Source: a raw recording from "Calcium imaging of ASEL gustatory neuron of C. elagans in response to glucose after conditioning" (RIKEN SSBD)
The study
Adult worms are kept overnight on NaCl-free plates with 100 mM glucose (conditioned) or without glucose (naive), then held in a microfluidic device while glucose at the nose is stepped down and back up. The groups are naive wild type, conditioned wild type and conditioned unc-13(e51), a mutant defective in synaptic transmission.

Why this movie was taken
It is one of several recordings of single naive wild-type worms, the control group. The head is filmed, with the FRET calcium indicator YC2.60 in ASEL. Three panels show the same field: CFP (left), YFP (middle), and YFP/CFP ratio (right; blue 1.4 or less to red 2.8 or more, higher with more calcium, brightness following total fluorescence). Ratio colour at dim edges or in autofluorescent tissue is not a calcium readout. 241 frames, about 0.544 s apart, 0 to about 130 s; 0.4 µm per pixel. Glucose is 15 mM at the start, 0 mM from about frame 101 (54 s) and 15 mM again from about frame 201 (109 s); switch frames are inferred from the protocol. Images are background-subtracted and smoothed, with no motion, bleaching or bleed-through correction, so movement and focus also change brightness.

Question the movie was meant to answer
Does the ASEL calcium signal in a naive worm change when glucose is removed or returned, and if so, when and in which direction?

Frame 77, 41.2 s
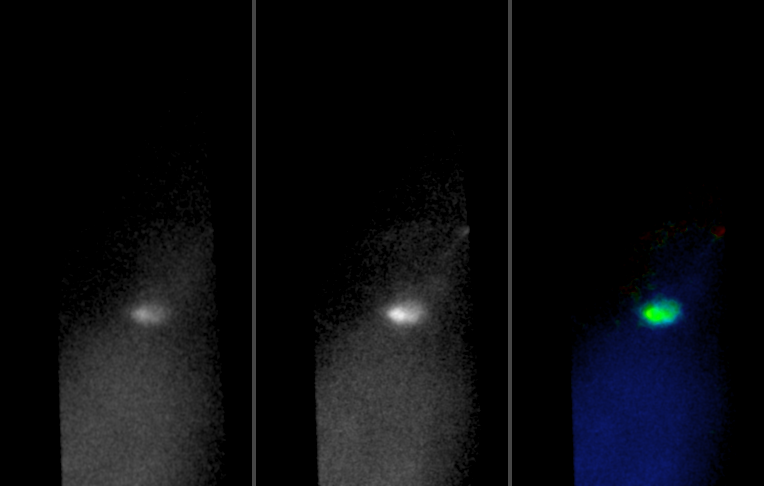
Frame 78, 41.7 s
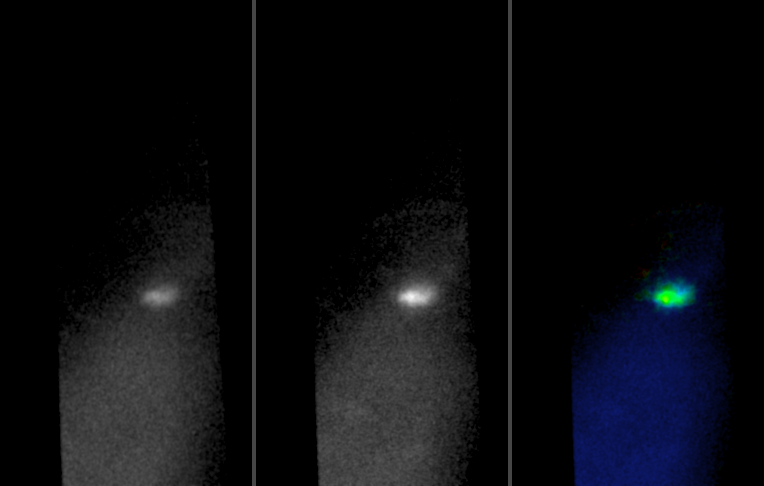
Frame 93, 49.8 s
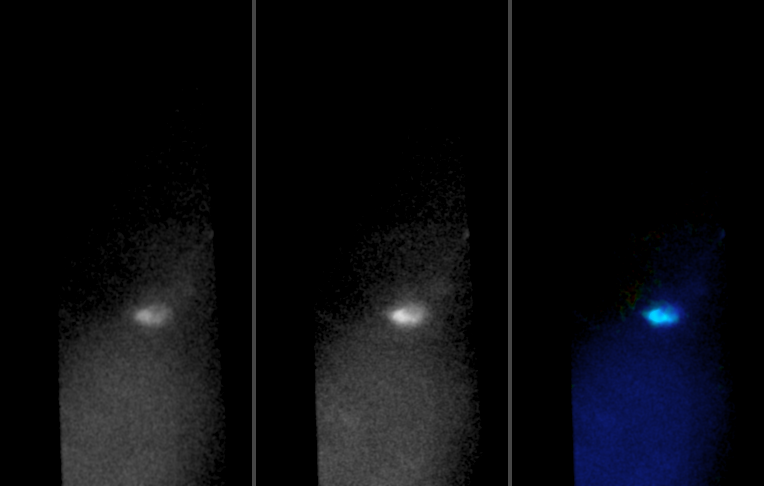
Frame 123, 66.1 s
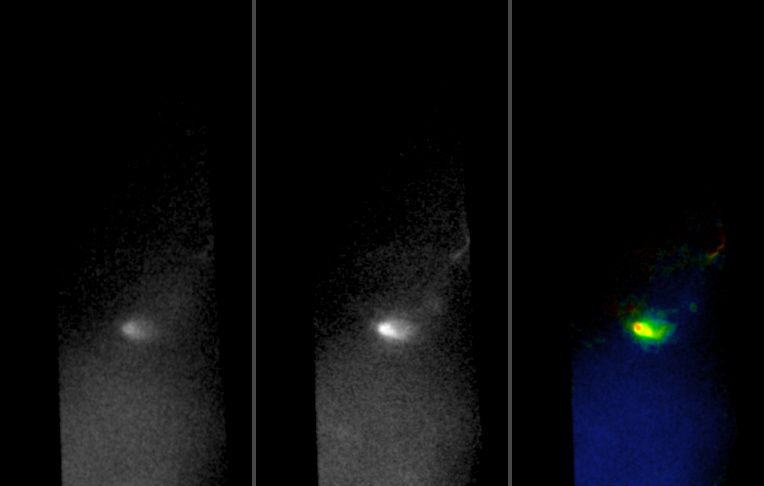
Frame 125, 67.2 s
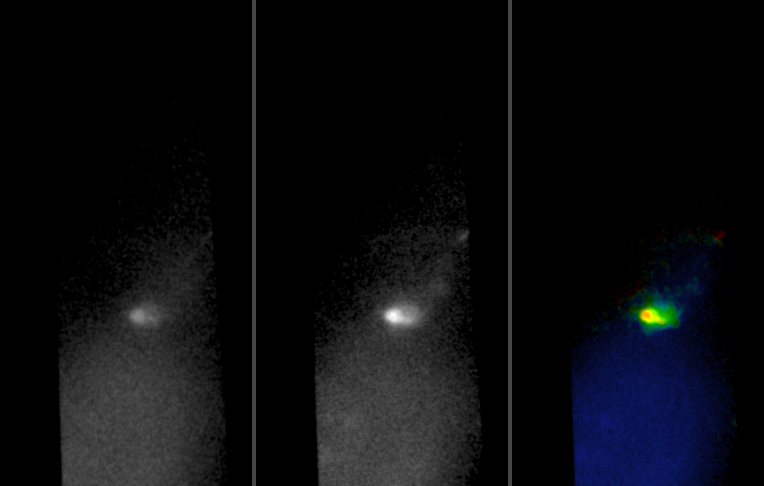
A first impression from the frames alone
ASEL in a naive worm is excited by glucose removal, an OFF response in a neuron best known for responding to salt increases. The soma YFP/CFP ratio leaves a flat 1.65 between 54.2 and 54.7 s, the inferred switch, reaches 2.15 at 55.2 s and holds about 2.6 to 2.65 from 57.4 to 62.8 s. CFP falls while YFP rises and the soma hardly moves, so this is very probably calcium. From other work ASEL is excited by salt increases, so a rise on loss of glucose means either a different input or a different sign of coupling. It occurs without glucose conditioning. Direct sensing, input from other neurons and an osmotic or flow cue all remain possible.

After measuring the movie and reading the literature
Taste neuron switches on when sugar is removed
In a worm never fed extra glucose, calcium in the left salt-taste neuron ASEL jumps within about a second of the expected moment of glucose removal and falls again after glucose returns, which the study behind the movie already reports as one of its main results.

ASEL is a taste neuron known for switching on when salt rises. In this naive worm it switches on when glucose falls. The rise is real. The cell-body ratio averages 1.71 over the ten frames before the inferred switch, is 1.69 at frame 101, 1.98 at 102, 2.63 at 107 and peaks at 2.73 at frame 110; CFP drops 20% while YFP climbs 20%. Three ways of choosing the pixels agree. The cell does move 2.6 um at onset, so 'hardly moves' is too strong, but larger moves elsewhere leave the ratio almost unchanged. A smaller unstimulated event about 15 s earlier shows that the baseline is quiet only locally.

The response is clear in five of six movies: three of four naive, one conditioned wild type and one conditioned unc-13. Its mean size exceeds every one of 100,000 random-time draws. Naive worm 13 is undecided: it was already rising, an earlier unstimulated step is larger, YFP does not rise, and its fall after glucose return is no faster than before. Naive worm 10 has an unstimulated event 0.87 times its response. YFP also fails to rise in the unc-13 movie, although CFP falls 43%. The ratio ends lower after return in six of six, faster than the ongoing decline in five of six.

The decisive tests of cause could not be run: no sham switch, non-sensed sugar, valve log or naive mutant is in the set. What is seen is a calcium-like rise tied to the switch; that glucose is sensed by ASEL's own cilium is inferred. Response in unc-13 argues against synaptic input, but only conditioned mutants were imaged. Glycerol adjustment to 350 mOsm argues against an osmotic cue, and the reported silence of ASER against a general flow artefact. Neuropeptide input is left open by the authors. The first reader's interpretation, which named these alternatives, is supported.

None of this is new. The source paper, PMC10503759, states in its abstract that ASEL activity increases when glucose decreases, reports elevation until glucose returns and equal initial activation in naive and conditioned worms, and by its Fig 2C and 2D captions plots the naive group with n=14. It also discusses the opposite signs for sodium and glucose; the salt side is independently shown in PMC6333676. This is an accurate reading of a known result.

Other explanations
1. Movement, focus, bleed-through or processing artefact (2%). For: 2.6 um shift at onset; surrounding ratio also rises; YFP does not rise in 2 of 6. Against: bigger moves without ratio steps, three masks agree, and CFP and YFP oppose in 4 of 6 including the main movie. 2. Unstimulated ASEL event coinciding with the switch (1% for the group; likely enough in naiveWT_13 alone to leave that movie undecided). Against: fastest step at 101-103 in 6 of 6, random-time null exceeded. 3. Osmotic cue (6%). For: no non-sensed sugar described in the imaging Methods. Against: buffer adjusted to 350 mOsm with glycerol, though matching of the 0 and 15 mM solutions to each other is not stated outright. 4. Flow or pressure cue at valve switching (6%). For: no sham described. Against: rise at removal but net fall after return, and ASER silent. 5. Classical synaptic input (5%). Against: one unc-13 movie here and n=12 in the paper respond; but only conditioned mutants. 6. Peptidergic or other unc-13-independent input (10%), left open by the authors.

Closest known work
PMC10503759 (opened): the source itself; same neuron, indicator, step, direction and groups, same naive response to removal. Nothing is left as new except single-worm detail (unstimulated events, one weak responder). PMC6333676 (opened): ASEL gives a fast response to an NaCl upstep and none to a downstep, ASER the reverse, citing Suzuki et al. 2008; confirms the sign contrast, but salt, not sugar. PMC6401061 (abstract only): all-or-none ASEL depolarisation to NaCl. PMC8429449 (abstract only): ASE and ASH salt plasticity.

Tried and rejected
Movement: the largest moves carry no ratio steps. Mask choice: CFP-selected and fixed-disc masks give the same rise. Background: ring subtraction keeps it. Clipping: wrong direction. Coincidence: random-time null exceeded. Processing: the movies are camera images (not projections or time averages) that were aligned, background-subtracted and smoothed in space; none of these steps mixes frames, so a step within one frame interval at the switch is not made by them, but raw camera files were not available and slow bleaching or focus drift may bias slow levels. All 241 frames of each movie were used, not an excerpt. My earlier statement of a clean repeat in 5 of 5 was narrowed to 4 of 5 after the a check test. Conditioned against naive was not compared: one conditioned WT movie is too few. Searches for other ASEL sugar or osmotic reports returned only the source.

